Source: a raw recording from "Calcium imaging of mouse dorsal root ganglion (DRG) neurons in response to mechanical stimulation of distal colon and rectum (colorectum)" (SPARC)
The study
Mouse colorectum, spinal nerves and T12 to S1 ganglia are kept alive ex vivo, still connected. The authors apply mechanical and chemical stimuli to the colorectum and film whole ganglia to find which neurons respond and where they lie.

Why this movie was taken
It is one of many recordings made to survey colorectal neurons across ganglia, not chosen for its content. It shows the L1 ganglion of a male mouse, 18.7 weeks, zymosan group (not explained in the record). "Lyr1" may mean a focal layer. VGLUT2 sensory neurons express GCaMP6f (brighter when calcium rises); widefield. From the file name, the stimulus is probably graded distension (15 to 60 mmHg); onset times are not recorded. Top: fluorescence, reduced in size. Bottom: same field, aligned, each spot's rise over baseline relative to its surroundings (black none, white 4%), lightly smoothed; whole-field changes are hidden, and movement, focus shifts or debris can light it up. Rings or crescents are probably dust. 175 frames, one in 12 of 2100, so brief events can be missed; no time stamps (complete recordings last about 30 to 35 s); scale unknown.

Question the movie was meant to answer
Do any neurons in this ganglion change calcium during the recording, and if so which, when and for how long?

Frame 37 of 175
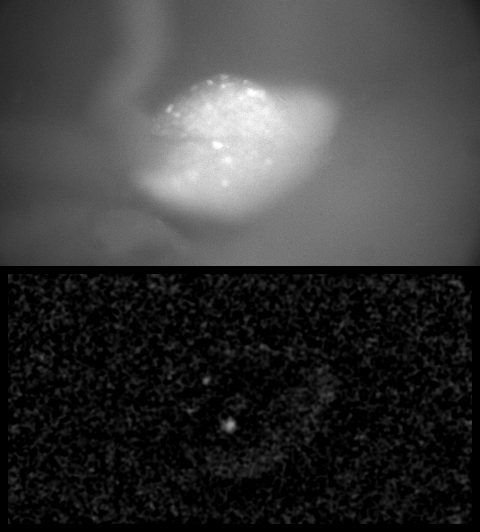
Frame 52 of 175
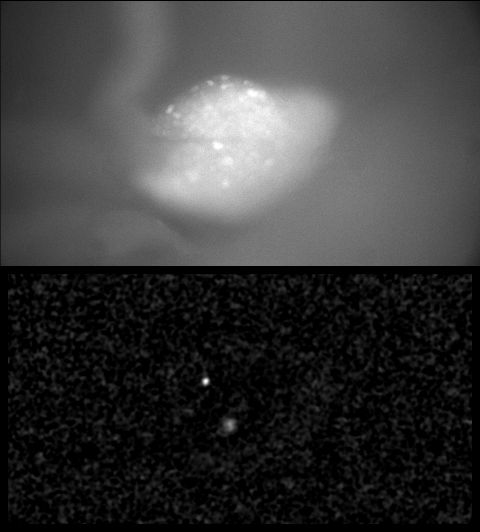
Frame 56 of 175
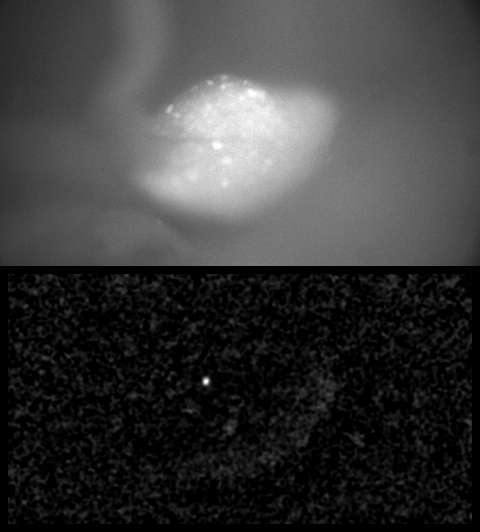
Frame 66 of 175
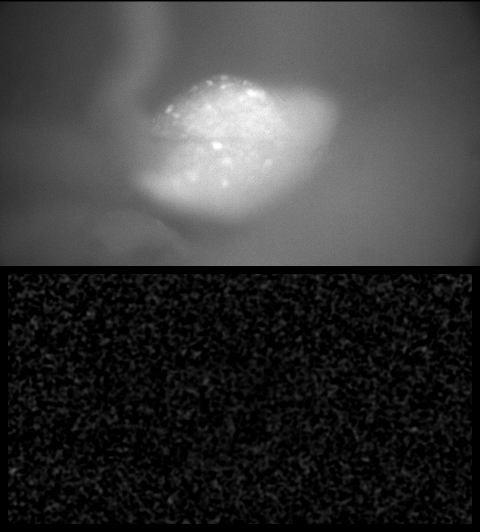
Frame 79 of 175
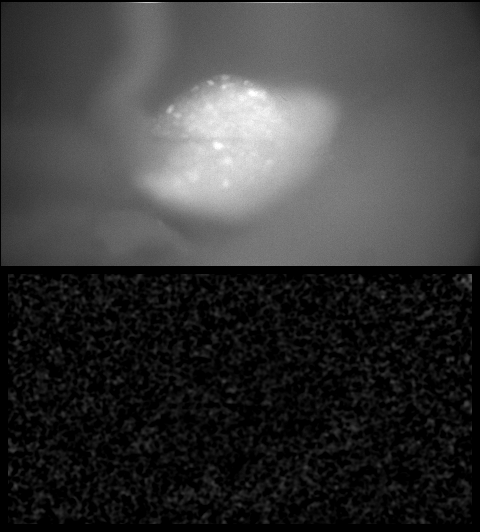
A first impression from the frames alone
Dome neuron fires during the weakest and strongest pulls but skips the two between. Frames: a compact, filled spot loads strongly from about frame 38 during the first pull (33-55). It shows no rise in the second (65-88) or third (97-120) pull, and from 142 loads more strongly in the fourth (129-153). The skipped pulls are larger than the first, and the map is nearly even in much of the second, so a comparable response should have shown. Established: the notes cite low-threshold colorectal afferents as answering every step and high-threshold ones only the higher steps; this cell fits neither class. Inference: possible causes are adaptation or refractoriness overcome only at high load, two spike-generating sites with different thresholds, local wall tone changing between steps, or spontaneous bursts that overlapped two of four pulls by chance.

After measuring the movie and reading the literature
Gut-ganglion neuron active in steps one and four
In one recording, one nerve cell in a mouse ganglion connected to the gut lit up during the first and last of four increasing pulls but not the two between; its timing fits the pulls no better than chance, so a link to stretch is not shown.

What cannot be tested comes first: there is one in-focus distension sweep of this cell, no recording without stimulus, and no pressure record. The claim that the neuron 'skips' steps therefore rests on one cell in one sweep, with bursts in two of four pulls. The one test of a stimulus link that could be run came out against it: 50 of 175 circular shifts of the trace put both burst onsets inside pulls, and 67 of 175 match the observed in-pull excess. With two bursts that test has little power, so independence is not shown either.

The description itself holds. Tissue displacement forms four rising plateaus, 0.80, 1.85, 3.54 and 6.88 reduced pixels. Cell A rose 10.6% in pull 1 and 16.0% in pull 4 relative to its surround; its means in pulls 2 and 3 were 0.32% and -0.29%, near or within the range of control spots. In pull 2 the template projection slightly exceeds controls, at 6% of burst 1, probably its tail. The spot is filled, fixed in place and decays smoothly. The result comes from the unsmoothed top panel, so the processed map did not create it; one frame in 12 could hide only very brief or very small events.

Three details bear on meaning. A flickered before pull 1, more than any of 338 controls, though only in 5 of 32 frames. Burst 4 began about 2.6 s into a nearly steady pull, against about 1 s in pull 1 (assuming 60 frames per second). Burst 1 faded before release, but burst 4 faded on release, the best sign that stretch contributes.

I favour irregular firing loosely coupled to stretch, at about 45%. A neighbour, cell B, is active at varying times in four of four movies of this ganglion, once without movement. Against me, A neither flickers nor bursts in the in-focus shear movie, and it was silent for frames 66-141. That leaves wall contraction (23%; muscular afferents respond to contraction, a check, and the 2021 bath lists no nifedipine) and depression after the first burst (22%) as serious rivals. Cause and mechanism are untested.

The nearest paper, PMC7991386, sorts afferents as answering all four pressures or only 30 mmHg and above. What is left as new is a single record that fits neither rule. One unrepeated sweep cannot define a class, and spontaneous DRG transients are known in another ganglion. Repeated sweeps at this focus, a no-stimulus recording and a pressure trace would decide.

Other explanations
1. Colon wall contraction or tone firing the ending (about 23%). FOR: muscular afferents are activated by contraction (review); the 2019 bath contained nifedipine, the 2021 recipe lists none; late onset in pull 4; a displacement creep near frame 139 just before it. AGAINST: a similar creep near frame 109 in pull 3 had no burst; the creep may be registration quantisation; no wall record. Untested.

2. Stimulus-locked response with depression after burst 1, overcome by the top step (about 22%). FOR: about 1.5 s between pulls; splanchnic muscular and mesenteric afferents adapt rapidly; burst 4 ends at release; A silent in shear, as expected of a cell sensitive to distension only. AGAINST: recovery at high load should come at pull onset, not 2.6 s later; flicker before pull 1. Untested.

3. Two spike-generating endings with different thresholds (about 5%). FOR: single mesenteric afferents can have several receptive fields. AGAINST: a low-threshold site should also fire in pulls 2 and 3.

4. Artefact of focus, motion, dust or saturation (about 3%). FOR: pulls move tissue and dust crescents light up. AGAINST: filled spot at a fixed place, smooth decay, no steps at movement edges, control spots flat.

5. Pulls not rising pressure steps (about 2%): displacement rises monotonically, but pressure is unrecorded.

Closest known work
Nearest: PMC7991386 (opened): same preparation, indicator and stepped distension, four rule-based classes. What is left as new: one cell, in one sweep, whose record fits neither the LT nor the HT rule.

PMC6513768 (opened, passages): 791 lumbosacral afferents, same LT/HT scheme; nifedipine in the bath; no skipping class found in passages read.

PMC6288476 (opened, passages): review; muscular afferents respond to contraction, splanchnic ones adapt faster than pelvic; mesenteric ones often rapidly adapting with noxious-range thresholds and can have several receptive fields. Bears on rivals 1-3; no non-monotonic step response in passages read.

PMC11017743 (opened, passages): spontaneous calcium transients in L4 DRG neurons in vivo in inflammatory pain, silenced by lidocaine. Same kind of activity as my best explanation; different ganglion, target and indicator (GCaMP6s), no gut.

PMC5739434 (opened, passages): rat bladder afferents firing in time with spontaneous contractions. Same idea as rival 1; different organ and species.

PMC3791392 (opened, passages): ongoing calcium discharge in mouse colonic spinal endings under maintained stretch, in hexamethonium and nifedipine; endings, not somata, and no graded steps.

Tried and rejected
Motion and focus artefact: control spots and the displacement trace do not match the signal. Processing: the bottom map is smoothed, baseline-relative and set to its own contrast, but both bursts and both gaps were re-measured in the unsmoothed top panel as soma over annulus, so projection or averaging did not make them. Keeping 1 frame in 12 could hide events shorter than about 0.2 s; GCaMP transients in the source paper last 1.31 s on average at 0.5 Hz, so isolated spikes would usually be sampled, but events within the 0.3-0.5% noise would be missed. The movie is a full-length excerpt of one recording and does not show activity before or after.

Hidden responses in pulls 2-3: at most 6% of burst 1 in pull 2 by template projection, while the same projection gives about 1 for bursts 1 and 4. Flicker controls in a check could include spots near A; repeated with those removed in a check, result unchanged. Flicker in the Lyr1 shear movie: none found, which went against my reading and lowered it. Link of bursts to pulls: not above chance. Testing A in Lyr2: dome blurred, absence not evidence. Border measure alone was quantised, so combined with residual registration. Peak finding found slow cells out of common step in 20200529, but no displacement trace to time steps; no cell following all four steps was found in the main movie, so a step-following positive control is missing.

